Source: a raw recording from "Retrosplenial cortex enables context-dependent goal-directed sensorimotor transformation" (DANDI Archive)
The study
Thirsty head-fixed mice lick for water after a 3 ms single-whisker deflection, rewarded in only one of two alternating background noises; licking after a 10 ms tone is always rewarded. The authors ask how context changes cortical activity from sensation to movement, using widefield imaging and, in some sessions, a blue laser aimed at one cortical site per trial.

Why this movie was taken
It is one of many sessions, a control in awake mouse PB195 with tdTomato (line inferred) and probably no ChR2. Brightness changes reflect blood, movement or stray light, not calcium. One dF/F panel shows left dorsal cortex through the skull (anterior right, lateral up, midline at bottom; the top right corner is outside the brain). Pixels 27.8 µm; single cells not resolved. Four 5 s trials are joined, so the picture jumps at 5, 10 and 15 s; 0.1 s per frame (5 raw frames averaged). Trials: 1.0 s no stimulus (brown noise, whisker unrewarded); 6.0 s whisker (pink, rewarded), lick ~7.0 s, water; 11.0 s no stimulus; 16.0 s tone, lick ~16.8 s, water. The laser is on for 1 s from each time, just off the left edge, except 6.0-7.0 s at x 27%, y 46%. Each pixel's 25th percentile is subtracted (scale -3.6% to +7.6%); no haemodynamic, motion or bleaching correction.

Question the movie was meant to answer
Without a calcium signal, does brightness change with laser, stimuli or licking, and if so where and when?

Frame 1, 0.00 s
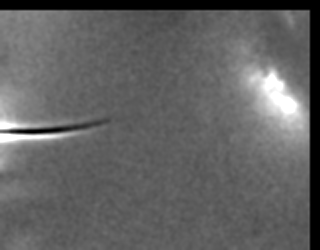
The dorsal cortex of this awake mouse carries the circuit for a whisker-to-lick decision. In related work, whisker input reaches barrel cortex (posterior-lateral), spreads to whisker motor cortex, and engages frontal tongue-jaw areas before licking. Calcium imaging would follow that sequence, but tdTomato does not report spiking. Light leaving this cortex should vary mainly as haemoglobin absorbs it: active neurons dilate nearby arterioles, and the extra blood usually alters brightness over about a second. Movement and stray light can act faster. The control therefore asks what laser, whisker, tone and licking do to brightness without a calcium signal.

The mouse is now in the pre-stimulus second of an unrewarded-context trial, before the laser. Most of the cortex sits evenly near its own low baseline, with no focus over the central cortex and no vessel pattern standing out, so blood volume shows no strong regional change. Two places depart from this. A thin, tapering dark curve with bright flanks enters from the posterior edge; it is too sharp for a haemodynamic response and is probably a hair or fibre that has shifted relative to its usual position. A saturated patch lies along the anterolateral brain border, probably stray light or movement at the edge, although a local blood change cannot be excluded from one frame. Neither can be a response to this trial's laser.

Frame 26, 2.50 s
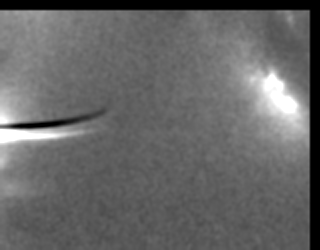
The cortex shows no regional response to the laser. Central cortex stays even and vessel-free before, during and after the 1.0-2.0 s pulse, so any blood-volume change it evoked is too small or diffuse to see here. The posterior edge brightens at 1.0-1.1 s but is back by 1.3 s with the laser still on, and it does not dim at offset, so this is not steady stray laser light. The posterior-midline edge is less quiet: it dips briefly by 1-2% at 0.4, 0.9, 1.4 and 2.1 s, regardless of the laser. Large veins run here, so this may be venous pulsing. Regular breathing in head-fixed mice is faster, near 2.5 Hz (PMC6893036), so breathing is only a guess.

What else changes is probably the animal's movement. At 0.8 s the hair-like curve fades and the anterolateral patch shrinks for a single 0.1 s average as the rim outside the brain brightens; the patch is back by 0.9 s. The posterior-midline edge brightens with this twitch and then dips. By 1.2 s the hair lies more laterally, then drifts only slightly back. The twitch precedes the laser and the hair's displacement outlasts it, so laser light cannot explain either, although the larger shift falls near laser onset and a reaction to it remains possible.

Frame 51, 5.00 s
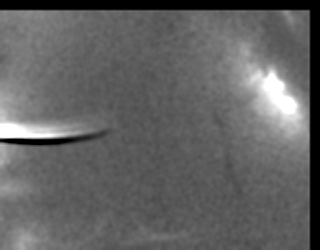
After the laser is off, the cortex dims for about a second following a brief movement, probably a mixture of spontaneous blood-volume rise and altered light. The anterolateral patch swells sharply at 2.8-2.9 s, falls below its earlier size at 3.6-3.9 s and recovers by 4.4 s, while the hair-like curve shifts slightly toward the midline from 3.3 s and then settles; together these suggest that the mouse moved. The posterior-midline edge darkens first, but only for about 0.2 s at 2.8-2.9 s, so that is a separate brief pulse. The slower dimming starts in lateral cortex at about 3.1 s, spreads to the centre and is deepest near 3.7-3.8 s, about 1-2% down.

Faint dark lines across anteromedial cortex at 3.4-4.2 s look like veins. They darken without a bright companion edge, as expected if more haemoglobin absorbs light and less like a sideways brain shift. The final recovery includes a step of about 0.5% within 0.1 s at 4.4 s across central cortex, too sudden for dilation alone. With no stimulus and the laser off since 2.0 s, arousal or movement is the likeliest driver; a late laser effect cannot be excluded from one trial.

The 5.0 s frame opens the rewarded-context trial, so the abrupt medial position of the hair, the faint anterior vessel line and the brighter midline streaks reflect a different moment, not a response.

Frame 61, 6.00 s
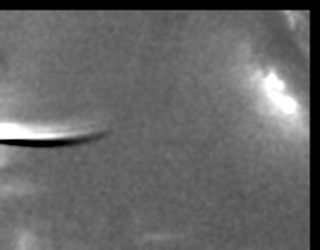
While the mouse waits in the rewarded context, its cortex is quiet, giving the upcoming whisker trial a fairly stable baseline. The centre brightens slowly by about 0.6% to 5.6 s and then holds, with no sign of the broad dimming seen late in the first trial. A faint dark vessel line across anteromedial cortex is visible at first, then becomes hard to follow by 5.7 s and is gone at 6.0 s. Fading along with this brightening, its blood content may be easing back, or the brain may be settling slightly.

At 6.0 s, as whisker stimulus and laser begin, the rim outside the brain brightens abruptly, the anterolateral patch shrinks slightly and the hair-like curve edges toward the midline. These changes appear within one 0.1 s average, too fast for a blood response and more like a small movement or altered stray light. The glow lateral to the hair's base had already weakened by 5.9 s, so it is not part of this onset. The laser's target, still clear of the hair, shows no spot, and posterior-lateral cortex no focal whisker response; a haemodynamic one would not be expected yet.

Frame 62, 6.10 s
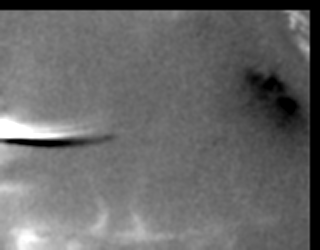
The mouse probably moves abruptly 0.1-0.2 s after the whisker stimulus, well before its lick at about 7.0 s. The anterolateral patch flips from far above its baseline to below it within 0.1 s. That is too fast and large for a usual blood response, and the dark lobes sit almost where the bright ones were. Light reaching a fixed spot at the brain edge has therefore probably been cut, perhaps by the face or body moving.

The rim outside the brain stays bright, the hair's tip shifts slightly, and midline vessels and the short branches joining them brighten by 2-4%, with a weaker brightening over medial cortex. The vessels brighten along their whole width, without a dark companion edge. Less blood in these veins would do this, because movement can push venous blood out much faster than arterioles can dilate; a small change in brain height or focus is also possible. The whisker, laser or a spontaneous movement could be the trigger; timing alone cannot separate them.

The laser's target shows no spot, and posterior-lateral cortex no focal whisker response. Interpreted as calcium, the anterolateral flip could pass for rapid frontal suppression.

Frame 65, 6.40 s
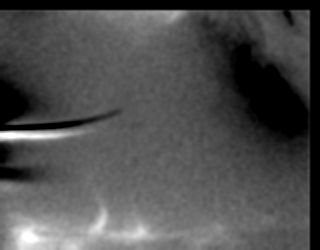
The mouse probably makes a second, larger movement 0.2-0.4 s after the whisker stimulus, still more than half a second before the lick. The hair-like curve leaves its medial position, appears at two positions in the 6.2 s average (so it probably moved during that 0.1 s), and lies clearly more laterally by 6.3 s. The anterolateral dark patch, slightly weaker at 6.2 s, expands abruptly at 6.3 s as the rim outside the brain dims. At 6.4 s dark patches enter from the posterior edge on both sides of the hair. This staggered sequence favours the body, face or fur blocking or redirecting light; it could be early lick preparation or a startle. The laser is on throughout, so its switching is not the cause.

The lateral posterior patch should not be read as a barrel-cortex response: it is abrupt and clings to the edge. Central cortex dims by less than 1% and diffusely, possibly early blood change but equally altered light. The bright midline vessels barely change, so what brightened them outlasts the hair's movement. The displaced hair now lies almost on the laser's target and would hide a weak spot there.

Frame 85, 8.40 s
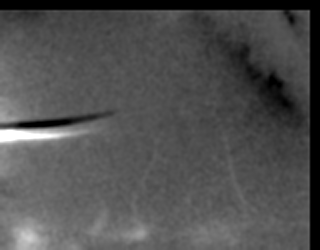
The mouse is probably licking and drinking through this interval, and the edge signals look like continuing face and body movement. The posterior edge is already dark before the listed lick at about 7.0 s and deepens from 6.7 s; it engulfs the hair's base at 7.7 s, clears abruptly at 8.0 s and returns faintly at 8.3 s. The anterolateral patch fills the border until 7.0 s, almost vanishes at 7.3 s, is large again by 7.5 s and shrinks from 8.3 s. The two ends do not change together, so a single brain-wide blood response cannot explain both. The hair stays lateral throughout, so its displacement does not set the darkness.

Central cortex dims slowly to about 1% below baseline at 8.2 s, which fits delayed blood-volume rise from arousal or movement, but most of this lifts within 0.2 s, so altered light also contributes. The midline vessels weaken, recover at 7.7-7.8 s, then fade at 8.1-8.2 s. One curved anteromedial vessel briefly shows paired bright and dark edges, which supports a small brain shift, while its neighbour stays singly bright, closer to reduced venous blood.

The hair covers the laser's target, so the lack of a spot there says little; barrel cortex shows no distinct focal response.

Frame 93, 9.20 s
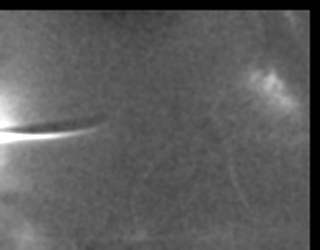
The mouse is probably still moving about two seconds after its listed lick, perhaps while finishing the water, and by 9.2 s it may be returning toward its earlier posture. The anterolateral dark patch expands within 0.1 s at 8.5 s, stays large to 8.8 s, nearly vanishes at 8.9 s and is above baseline by 9.1 s, though still well short of its level before the whisker stimulus. Such switching is too fast for blood volume and strengthens the case for face or body shading.

The hair swings toward the midline by 8.6 s, returns laterally by 9.1 s and is moving back at 9.2 s. The posterior edge is bright at 8.5 s, darkest at 8.9 s as the anterolateral patch recovers, then bright again, so different moving parts probably shade the two ends.

The midline vessels brighten slightly at 8.5-8.6 s and have mostly faded by 8.8 s, while the anteromedial vessel remains a single bright line until about 9.1 s. Their separate timing fits blood refilling different veins at different rates, or a small brain shift that affects them unequally. Central cortex shows only slight, diffuse changes. With the laser off since 7.0 s, its switching cannot explain these changes.

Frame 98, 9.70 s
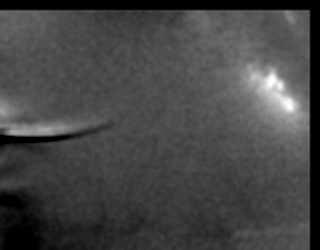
The mouse probably shifts posture again about 2.5 s after its lick. The hair-like curve swings toward the midline within 0.1 s, by 9.3 s, then stays there, back on the medial side where it lay before the whisker stimulus. The animal is not yet still: the anterolateral patch nearly vanishes at 9.4-9.5 s and is bright again by 9.7 s while the hair barely moves, so different parts probably alter the light at the two sites.

A new change appears in medial cortex, and it looks venous. The anteromedial vessel stands out bright at 9.4-9.5 s and is dark in the same place by 9.7 s. The midline vessels and their short side branches darken with it, the posterior-midline edge falls by about 6%, and the medial half dims, while lateral cortex hardly changes. Veins that switch from bright to dark without moving suggest blood refilling the midline drainage, perhaps with a breath, swallow or straining effort. Such a pressure-driven change can be far quicker than arteriole dilation. Shading near the posterior edge or a change in brain height may add to it. The laser has been off since 7.0 s, so its switching is not the cause.

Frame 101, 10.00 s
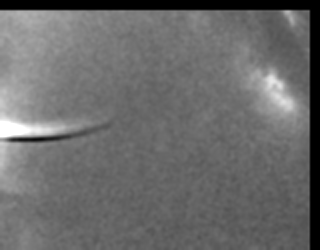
The mouse is probably still shifting posture as the midline veins lose their extra darkness. The posterior-midline darkness and dark vessel branches are still strong at 9.8 s and mostly gone by 9.9 s, about 0.3 s after they began. That is too brief for a dilation response, but it does not exclude venous filling, because a pressure pulse from breathing or straining can empty veins as fast as it fills them. The vessel-shaped pattern favours this over plain shading, though a brief change in brain height cannot be separated from it. A faint, diffuse medial dimming remains. The hair stays in place while the anterolateral patch weakens at 9.8 s and saturates at 9.9 s, again suggesting that different parts alter the light at the two ends.

The 10.0 s frame opens the third trial, so the brighter cortex and the smaller anterolateral patch are not a rapid recovery. The cortex starts this trial even and free of visible vessels, roughly 1% above its low baseline, perhaps with less absorbing blood or more stray light. The hair lies almost where it ended the last trial, so that resting position carries over or recurs.

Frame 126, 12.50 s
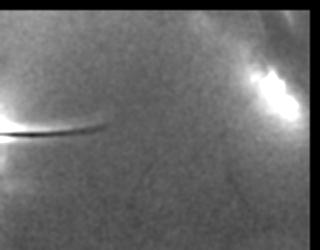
With no whisker or tone to process, the cortex shows no focal response around the laser pulse, but the mouse twitches and its midline veins briefly darken. At 12.0 s the anterolateral patch dips and the rim outside the brain brightens; at 12.1 s the hair's base jumps toward the midline. Then, within 0.1 s at 12.2 s, the posterior-midline edge falls by almost 3%, the medial half dims by about 0.7% and thin vessels in anteromedial and medial cortex turn dark. The change eases by 12.4 s and lingers faintly at 12.5 s. More blood in these veins would give dark vessels with no bright partner; the abrupt onset suggests a pressure pulse or small brain movement rather than arteriole dilation.

A smaller version of the same order occurs at 10.8-10.9 s, before the laser: the patch dips, then the posterior-midline edge darkens. The laser is therefore not required, although its 12.0 s offset coincides with the later twitch. The anterolateral patch is slightly larger during the 11.0-12.0 s pulse and largest at 12.5 s, with the laser off. The hair's base lies slightly more laterally during the pulse and again at 12.5 s, so the laser is not required for that state either.

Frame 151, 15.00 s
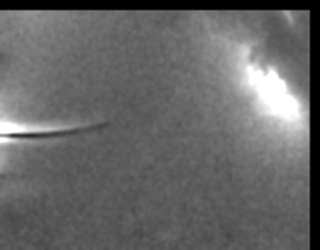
The medial cortex does not keep filling with blood; its veins darken in brief pulses. The dimming has lifted and the vessels have faded by 13.3 s. The mouse then probably twitches: at 13.4 s the anterolateral patch shrinks and the rim outside the brain brightens. At 13.6 s the posterior-midline edge drops to its darkest of this trial, midline branches and the anteromedial vessel turn dark and the patch swells. Almost all of this is gone at 13.7 s. A weaker, longer dimming with a faint vessel line follows from 13.8 s and largely clears by 14.6 s.

The sharp pulse comes with the hair's base toward the midline and the weaker one with it more lateral, so neither hair position explains the darkening. A pulse of venous filling after a small movement, perhaps with a breath or swallow, fits the vessel shape; a slight change in brain height may contribute. Several separate dips, from 0.2 to 2.2 s after laser offset, fit poorly with one delayed laser response, although one trial cannot rule it out.

The 15.0 s frame opens the tone trial. Its larger anterolateral patch and weaker glow beside the hair are not a response; the cortex is even, with no obvious vessels, before the tone.

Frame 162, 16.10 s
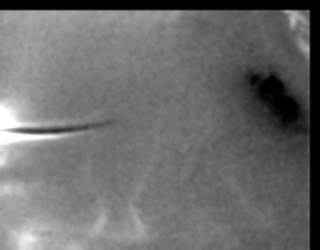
The mouse probably makes a fast, stimulus-triggered movement to the tone, well before its lick at about 16.8 s. The anterolateral patch shrinks by 15.4 s and then holds steady. At 16.0 s it starts to weaken as the rim outside the brain brightens, and by 16.1 s it is far below baseline and the midline vessels stand out. The same combination followed the rewarded whisker stimulus, yet neither laser-only trial showed it, so laser light alone looks unlikely; the tone's effect shows that whisker deflection is not required. In another session of this mouse, a tone without a registered lick gave the same flip, whereas an unrewarded whisker trial with the laser did not. That fits a learned preparatory face or jaw movement better than a reflex startle. Jaw and tongue movements before licking are known in related tasks on hit trials and absent on misses (PMC8285666).

The hair's base shifts slightly laterally, and the cortex brightens broadly, opposite to the usual effect of added blood. The posterior-midline edge, dark at 15.9 s, rises by more than 6% with the vessels. Blood leaving the midline veins would do this, as would altered light or brain height; arteriole dilation would be too slow. No tone-specific cortical focus appears.

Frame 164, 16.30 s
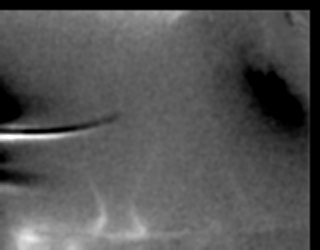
The mouse probably makes a second, larger movement 0.2-0.3 s after the tone, about half a second before its lick. The anterolateral dark patch weakens at 16.2 s. By 16.3 s it has expanded, the rim outside the brain has dimmed, and the posterior edge has flipped from bright to dark on both sides of the hair. The whisker trial showed the same two steps, with the patch expanding at the same delay and the posterior darkening about 0.1 s later; its lick also came about 0.2 s later. The onset therefore looks locked to the stimulus, but with two trials and 0.1 s averages a movement that prepares the lick cannot be separated from orienting, and laser onset shares the timing.

The hair barely moves this time, so its swing is not needed for the posterior darkening; the body or fur probably shades that edge. Central cortex also loses most of its broad brightening within 0.1 s, too fast for a dilation response. Midline vessels sharpen and stay bright along their whole width, which fits veins holding less blood during the effort at least as well as a small brain shift. No auditory or frontal focus appears.

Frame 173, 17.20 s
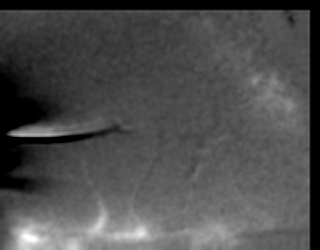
The mouse probably holds its tone-evoked movement until it licks, then shifts posture again as it drinks. The anterolateral dark patch grows until 16.6-16.8 s, spanning the listed lick, while the posterior darkness clears at 16.4-16.6 s and flickers back at 16.7 s. From 16.9 s the two ends reverse: darkness re-enters posteriorly and engulfs the hair's base at 17.0 s, and the anterolateral patch collapses, ending slightly above baseline by 17.2 s. The hair edges toward the midline. In the whisker trial the posterior edge was already dark before the lick and covered the hair's base only about 0.7 s after it, so this darkness is not locked to licking at one delay.

The laser switches off at 17.0 s, but this darkening starts earlier and partly lifts with the laser still off. Lost stray laser light could add to it but cannot explain it all.

Lateral cortex loses almost 2% between 16.8 and 17.0 s, in step with the posterior darkness, so that drop is mostly altered light. Central cortex has declined more slowly since the tone and could include arriving blood. Anteromedial vessels gain paired bright and dark edges, favouring a small brain shift there, while midline vessels remain bright. No focal frontal response to licking appears.

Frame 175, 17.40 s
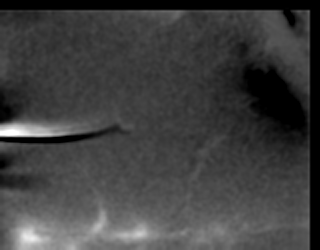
The mouse probably makes another quick face or body movement about 0.6 s after its tone-trial lick, likely while drinking. The anterolateral patch, slightly bright at 17.2 s, is near baseline at 17.3 s and far below it by 17.4 s. Blood volume cannot usually switch that fast, and the laser has been off since 17.0 s. Licks in mice usually repeat several times per second, but the earlier dark phase of this patch lasted about a second, so it probably follows posture or a sustained face movement rather than single tongue strokes.

The posterior darkness recedes more steadily and has already shrunk by 17.3 s, before the anterolateral flip, while the hair barely moves. This again suggests separately moving parts.

Anterior cortex dims in a gradient around the patch, so that part is probably shading. Central cortex drops by about 0.6% in the same 0.1 s, so this step is probably shading too, on top of a slower decline that could include blood. A thin dark medial vessel line fades and the anteromedial vessel becomes a single bright line, favouring a small brain shift. No separate frontal lick response appears.

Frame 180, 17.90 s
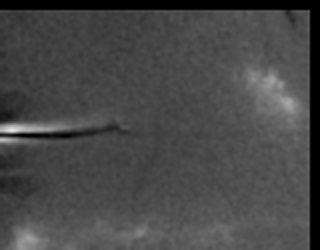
The mouse probably relaxes out of its drinking posture about 1.1 s after the tone-trial lick. Within 0.1 s, by 17.9 s, the anterolateral patch flips from far below to above baseline, the dark mark on the rim outside the brain shrinks and the anteromedial vessel disappears. The midline vessels fade less abruptly, losing most of their extra brightness between 17.7 and 17.9 s. One movement therefore probably changes the edge light, while the veins regain blood or the brain settles over about 0.3 s.

Before that, the animal is still moving. At 17.6 s the anterolateral patch shrinks as darkness surges around the hair's base and the vessels sharpen; all three partly reverse at 17.7 s, while the hair barely moves. This brief pulse could be a lick or swallow on top of the held posture, but 0.1 s averages cannot resolve licking rhythm.

Central cortex is left even, with the anterior dimming lifted, so that dimming was mostly shading. The centre remains about half a percent below baseline, leaving room for only a small, diffuse blood-volume rise after the lick.

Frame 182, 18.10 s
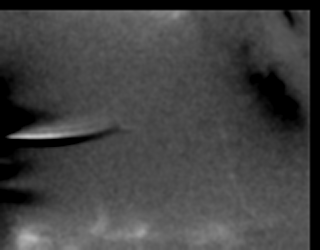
The mouse's apparent relaxation was only a pause of about 0.2 s. By 18.1 s, some 1.3 s after the lick, it probably makes another vigorous movement, perhaps more licking or a body adjustment. The hair's base edges toward the midline at 18.0 s while the anterolateral patch stays bright. Within the next 0.1 s the patch flips far below baseline and darkness enters the posterior edge on both sides of the hair. After the whisker and tone, the posterior darkening came 0.2-0.3 s after the patch flipped. Here both ends change within one 0.1 s average, so one larger movement may shade both.

Midline vessels brighten and a faint anteromedial line returns, as in the earlier movements, again suggesting that the veins briefly hold less blood or the brain shifts slightly. With the laser off since 17.0 s and no new stimulus, neither is immediately needed for this pattern. The lateral edge brightens beside the border, probably redirected light rather than a sensory response; central cortex barely changes, so no broad blood-volume shift accompanies the movement.

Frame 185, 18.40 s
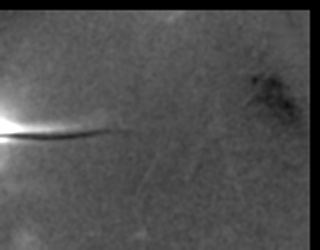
The mouse probably ends its vigorous movement in stages over about 0.3 s, some 1.4-1.6 s after the lick. At 18.2 s the posterior darkness has mostly receded while the anterolateral patch is still growing. By 18.3 s that patch collapses and the midline vessels fade, although remnants of posterior darkness persist. Only at 18.4 s does the posterior edge flip to bright on both sides of the hair, as the hair moves slightly laterally. This staggered recovery weakens my suggestion that one movement shades both ends; their shared onset may instead be coupled body and face movements.

The anterolateral patch stays mildly dark, so the mouse has not fully regained its 17.9-18.0 s posture. Faint thin lines appear in medial cortex as the midline vessels fade, suggesting a slightly different brain position rather than simple venous drainage. Central cortex remains even, so no broad blood-volume response is evident; the posterior brightening grades inward from the edge and, with the laser long off, fits returning stray light.

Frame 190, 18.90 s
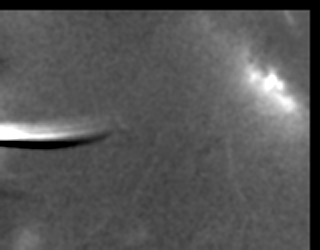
The mouse probably settles back toward its pre-tone posture, 1.6-2.1 s after the lick, with the face end recovering faster than the hair. The anterolateral patch goes from below baseline to bright within 0.2 s, holds roughly steady to 18.8 s, then saturates at 18.9 s. Its bright lobes occupy nearly the same places as the dark ones, so the light reaching a fixed border structure probably changes; blood volume should not reverse this quickly. The patch crosses its baseline about 1.8 s after the lick, against about 2.0 s in the whisker trial, perhaps as drinking ended, though two trials cannot establish that.

Meanwhile the hair-like curve drifts steadily toward the midline and darkens, while the glow lateral to its base shrinks. This gradual shift again suggests separately moving parts.

Central cortex stays even, with only faint vessel lines in medial cortex. Any delayed blood response to the tone or lick therefore remains too small or diffuse to separate here, and the laser has been off since 17.0 s.

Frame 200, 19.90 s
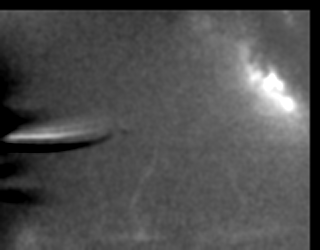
The mouse probably settles into a new body posture 2.3-2.6 s after its tone-trial lick and holds it to the end, so its return to the pre-tone state is incomplete. Darkness enters the posterior edge on both sides of the hair from 19.1 s, is strong by 19.4 s, then holds as the hair edges medially and stops. The anterolateral patch stays bright, peaking near 19.3 s, so posterior shading does not need the face movement. At 9.7 s in the whisker trial a bright patch also accompanied posterior darkness, but there the veins darkened; here they do the opposite.

This slower, sustained onset could suit blood volume, but the darkness hugs the edge while central cortex stays even. Thin medial and anteromedial vessel lines are bright rather than dark. They show no dark companion edge, so these veins probably hold somewhat less blood than at rest, or the brain sits at a slightly different height; venous filling is not the cause of the posterior darkness.

Across these four trials, the largest signals track apparent movement, including stimulus-triggered movement; no focal laser, sensory or lick response stands out. Smaller changes along the veins probably include blood.

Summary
In this control the cortex still handles whisker, tone and licking, but tdTomato does not report its spiking. Brightness can therefore follow blood absorption, brain position and light altered by the moving animal. In both no-stimulus trials central cortex stayed even through the laser (1.0-2.0, 11.0-12.0 s). A slow dimming with dark veins followed at 3.1-4.4 s, and abrupt dark pulses along the midline veins at 12.2 and 13.6 s came just after small twitches of the border light.

After the whisker (6.0 s) and the tone (16.0 s), the mouse probably moved in two steps, well before licking at about 7.0 and 16.8 s. By 0.1 s the anterolateral border flipped from bright to dark and midline vessels brightened; at 0.3-0.4 s darkness entered the posterior edge. The border's brightness is its resting level, because the low baseline comes largely from the darkened frames. Edge light and vessels kept switching while the mouse probably drank and shifted posture. The border recovered about 2 s after each lick, but posterior darkness persisted from about 19.1 s to the end.

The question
Partly answered. Brightness does change without a calcium signal, most strongly after whisker and tone and then around licking. The changes sit at the anterolateral border, the posterior edge around the hair-like curve and the midline vessels, as at 6.4 and 17.4 s, against 0.0 and 12.5 s. Switching of the border within 0.1 s favours movement and altered light over blood. Central cortex changes by only about 1-2%, diffusely, and no barrel, auditory or frontal focus appears. Earlier tdTomato controls in a related task likewise showed no clear whisker response but some positive midline and frontal signals (PMC8285666).

No laser spot appears. At the on-brain target this is informative only until about 6.2 s, because the hair then covers it; on-brain lasers in another tdTomato mouse also left no clear spot, whereas a calcium-indicator recording showed one of about 1%. Laser onset coincided with both stimuli here, but laser alone gave no flip. With one trial per condition and no correction or movement record, blood, movement and stray light cannot be fully separated, nor context effects tested.

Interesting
First, whisker and tone evoked nearly the same two-step pattern, although the licks differed by about 0.2 s. Another session of this mouse shows the flip after a tone without a registered lick, but not after an unrewarded whisker stimulus with the laser. This favours a learned preparatory face or jaw movement over a startle. I am moderately sure; face and body video, with stimuli given without laser in both contexts, would test it.

Second, the same veins brighten during movement (6.4, 8.6 s) and darken in pulses at rest or on settling (9.7, 12.2, 13.6 s), mostly without paired bright and dark edges. Venous blood leaving and refilling under pressure fits this better than a sideways brain shift, although one anteromedial vessel does show paired edges at 7.7 s, and licking is known to move the brain (PMC12119086). I am moderately sure; image registration and imaging at a haemoglobin-sensitive wavelength would separate them.

Third, brief dips at the posterior midline recur about every 0.5-0.7 s in the first trial, and similarly in another session of this mouse. They could be breathing or venous pulsing. My confidence is low; a respiration sensor with the unaveraged frames would decide.

